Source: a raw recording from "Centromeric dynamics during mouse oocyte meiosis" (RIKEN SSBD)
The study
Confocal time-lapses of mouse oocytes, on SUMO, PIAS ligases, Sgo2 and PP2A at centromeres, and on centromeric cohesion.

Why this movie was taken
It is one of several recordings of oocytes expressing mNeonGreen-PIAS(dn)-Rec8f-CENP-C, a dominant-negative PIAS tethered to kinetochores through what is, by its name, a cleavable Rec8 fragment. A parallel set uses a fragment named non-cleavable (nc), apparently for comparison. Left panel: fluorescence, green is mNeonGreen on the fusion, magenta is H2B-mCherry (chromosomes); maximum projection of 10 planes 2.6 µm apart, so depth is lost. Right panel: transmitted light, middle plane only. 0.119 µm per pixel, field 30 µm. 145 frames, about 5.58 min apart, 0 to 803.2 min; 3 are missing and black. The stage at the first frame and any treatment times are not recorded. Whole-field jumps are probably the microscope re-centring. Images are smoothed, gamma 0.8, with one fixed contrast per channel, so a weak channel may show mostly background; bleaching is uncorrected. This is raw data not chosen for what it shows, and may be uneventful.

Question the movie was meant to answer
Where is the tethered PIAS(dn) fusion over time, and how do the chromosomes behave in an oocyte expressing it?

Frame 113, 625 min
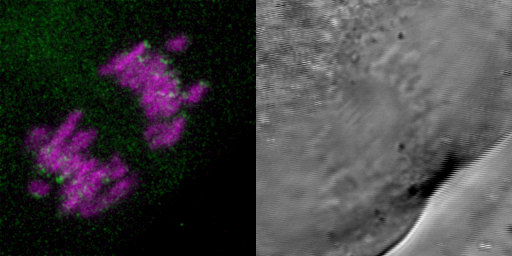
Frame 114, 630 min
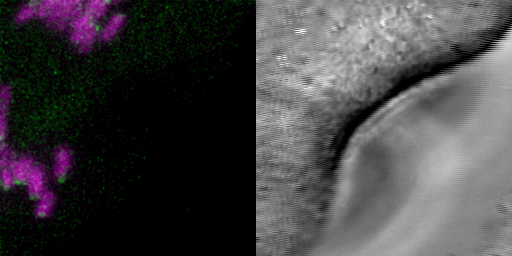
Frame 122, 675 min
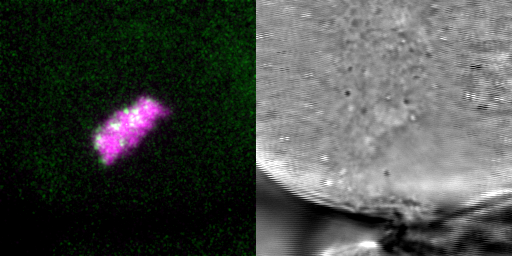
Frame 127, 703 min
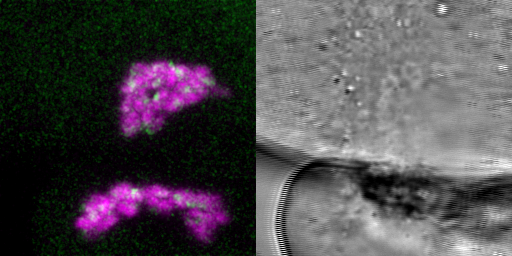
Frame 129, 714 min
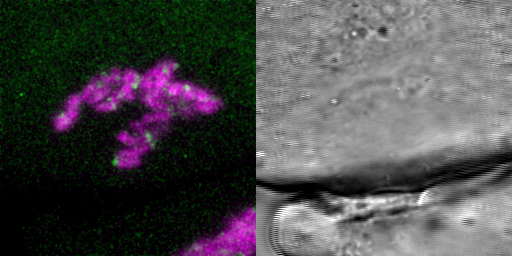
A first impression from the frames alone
The fusion with the nominally separase-cleavable Rec8 fragment stays on kinetochores through anaphase I and to the end of the movie. Seen: the homologs separate at 619-625 min, so separase was presumably active, yet foci remain on both sets at 625-630 min, are clear at 675 and 708-714 min and are still present, dimmer, at 803 min. There is no step loss at separation. Established: endogenous Rec8 next to kinetochores is protected by Sgo2-PP2A at this division, while arm Rec8 is cleaved. Inference: a Rec8 fragment held at the kinetochore by CENP-C may fall under that protection, or may be cleaved slowly, incompletely or with replacement by newly made fusion. According to the earlier comparison in the summary, two cleavable-fragment siblings lost foci to the noise level and this oocyte resembled a non-cleavable one, so the variation between oocytes is itself informative.

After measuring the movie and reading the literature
Supposedly cuttable kinetochore tag outlasts first meiotic division
In one mouse egg cell, a fluorescent protein held at the chromosomes' attachment sites by a linker that should be cut at the first meiotic division was still there about three hours later, as in two cells with an uncuttable linker, while it faded in the two comparable cells with the cuttable linker that could be followed that long; the cause is unknown.

The tests that would settle the cause could not be run: depth-corrected z-stacks with an uncleavable kinetochore marker, confirmation of the injected mRNA, and a block of translation or of Sgo2-PP2A. What follows is persistence in one oocyte, cause unknown.

When an oocyte completes its first meiotic division, separase cuts Rec8 on chromosome arms and homologs part. This fusion, PIAS(dn) held at kinetochores through a nominally cleavable Rec8 fragment, should then lose its green end. Here it stays. Both sets carry foci at separation, and foci last to 803 min: contrast 44.1 over the last 12 frames against 24.4 for noise on the same chromatin, a null that fits the foci-free first frames. Late foci keep 0.65-0.72 of pre-anaphase strength.

The claim of no step loss does not hold up as stated. Nothing changes in the frame of separation, but contrast then falls to 0.63 and rises to 1.56 on compact chromatin, the pattern named beforehand as refuting. Both uncleavable oocytes dip too, to 0.20 and 0.37, then partly recover. Maximum projection of widely spaced planes, chromatin compaction, and cropping in frames 114-117 could produce the dip and some of the rise. They are unlikely to create foci that last through meiosis II in one oocyte and not in its siblings.

In meiosis II, 2 of 2 testable cleavable siblings fall low (L38 0.06, L34 0.24 then 0.18), while 2 of 2 uncleavable oocytes opened keep 0.44 and 0.48. A third cleavable sibling, L39, leaves the field and cannot count. All three siblings hold foci into telophase, and L34's stay bright for over an hour, so loss is gradual and variable.

Two ordinary accounts remain nearly tied. Cutting may be incomplete or offset by fresh fusion: L21's telophase rise resembles L34's. Or L21 carries the uncleavable construct: its late retention fits, though it exceeds both uncleavable oocytes, and the file name says otherwise; position numbers are only a hint. Sgo2-PP2A protection is less likely, because the same fragment is lost in the two siblings, and published work proposes that centromeric REC8 is itself cut in meiosis I.

The record holds no results. The likely paper, Ding et al. 2018, could not be opened; its Figure 4A-C probably shows the group difference. The nearest paper I opened, PMC12017502, follows chromatin-wide Rec8 and Scc1 sensors that are cut. What is left as new is a single kinetochore-tethered exception, with a labelling error not excluded. It merits a low score.

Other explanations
(a) The oocyte carries the nc construct or was mislabelled: about 35%. For: final level is retained as in 2 of 2 nc oocytes. Weak hint: on 160701 nc oocytes are L1 and L26 and the cleavable one L39; on 160623, L21 lies apart from L34 and L38. Against: the file name; no nc movie dated 160623 is listed (list may be incomplete); its telophase rise resembles L34; its late level (0.65-0.72) exceeds both nc oocytes (0.41-0.48).
(b) Protection of the fragment by Sgo2-PP2A (first reader's idea): about 10%. For: established protection of pericentromeric Rec8. Against: the same fragment is lost in 2 of 2 testable siblings. Untested: no Sgo2 or PP2A perturbation.
(c) Low separase activity after homolog separation: about 8%. Against: homologs part within a frame or two. Untested: no separase reporter.
(d) Artefact: about 7% for persistence itself. Noise null, visible foci and green/H2B argue against.

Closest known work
Nearest opened: PMC12017502 (passages): H2B-linked Rec8 and Scc1 separase sensors in mouse oocytes, cleaved with the same timing (Rec8 n = 4, Scc1 n = 5). Same: a Rec8 fragment as separase substrate, live. Differs: chromatin-wide, not at kinetochores. Left as new: one kinetochore-tethered case that keeps its signal, cause unknown.
PMC12436617 (opened, passages): sensor lost from chromosomes at anaphase I, uncut without separase; different location.
PMC9656630 (opened, passages): review; cutting of a Rec8 sensor needs S482 phosphorylation, which Aurora B/C provide.
PMC8629431 (opened, passages): proposes that centromeric REC8 is cleaved in meiosis I while pericentromeric REC8 stays protected.
PMC8013787 (opened, passages): protection and deprotection of centromeric Rec8; no tethered sensor in the passages seen.
PMC4412405 (abstract only): C. elegans CPAR-1 tail signal lost as homologs separate.
Ding et al. 2018 (no PMC id, not opened): probably these same data.

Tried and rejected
On rechecking, L39 was withdrawn as a case of loss because its chromosomes leave the field, and the mislabelling account was lowered because L21's telophase rise resembles L34. A first script returned no output and is not used. A check used a wrong anaphase frame for nc L12 (65) and stopped on an empty window; a check corrects it (73; nc L1 set to 61). The dip as proof of cleavage and the telophase rise as proof of reloading were rejected because nc oocytes show both. Absolute comparison of expression between oocytes was rejected: contrast is set per movie. Not done: sister cohesion in meiosis II, other detector settings, nc L19 and L26. A guessed PMC id was not in the collection.

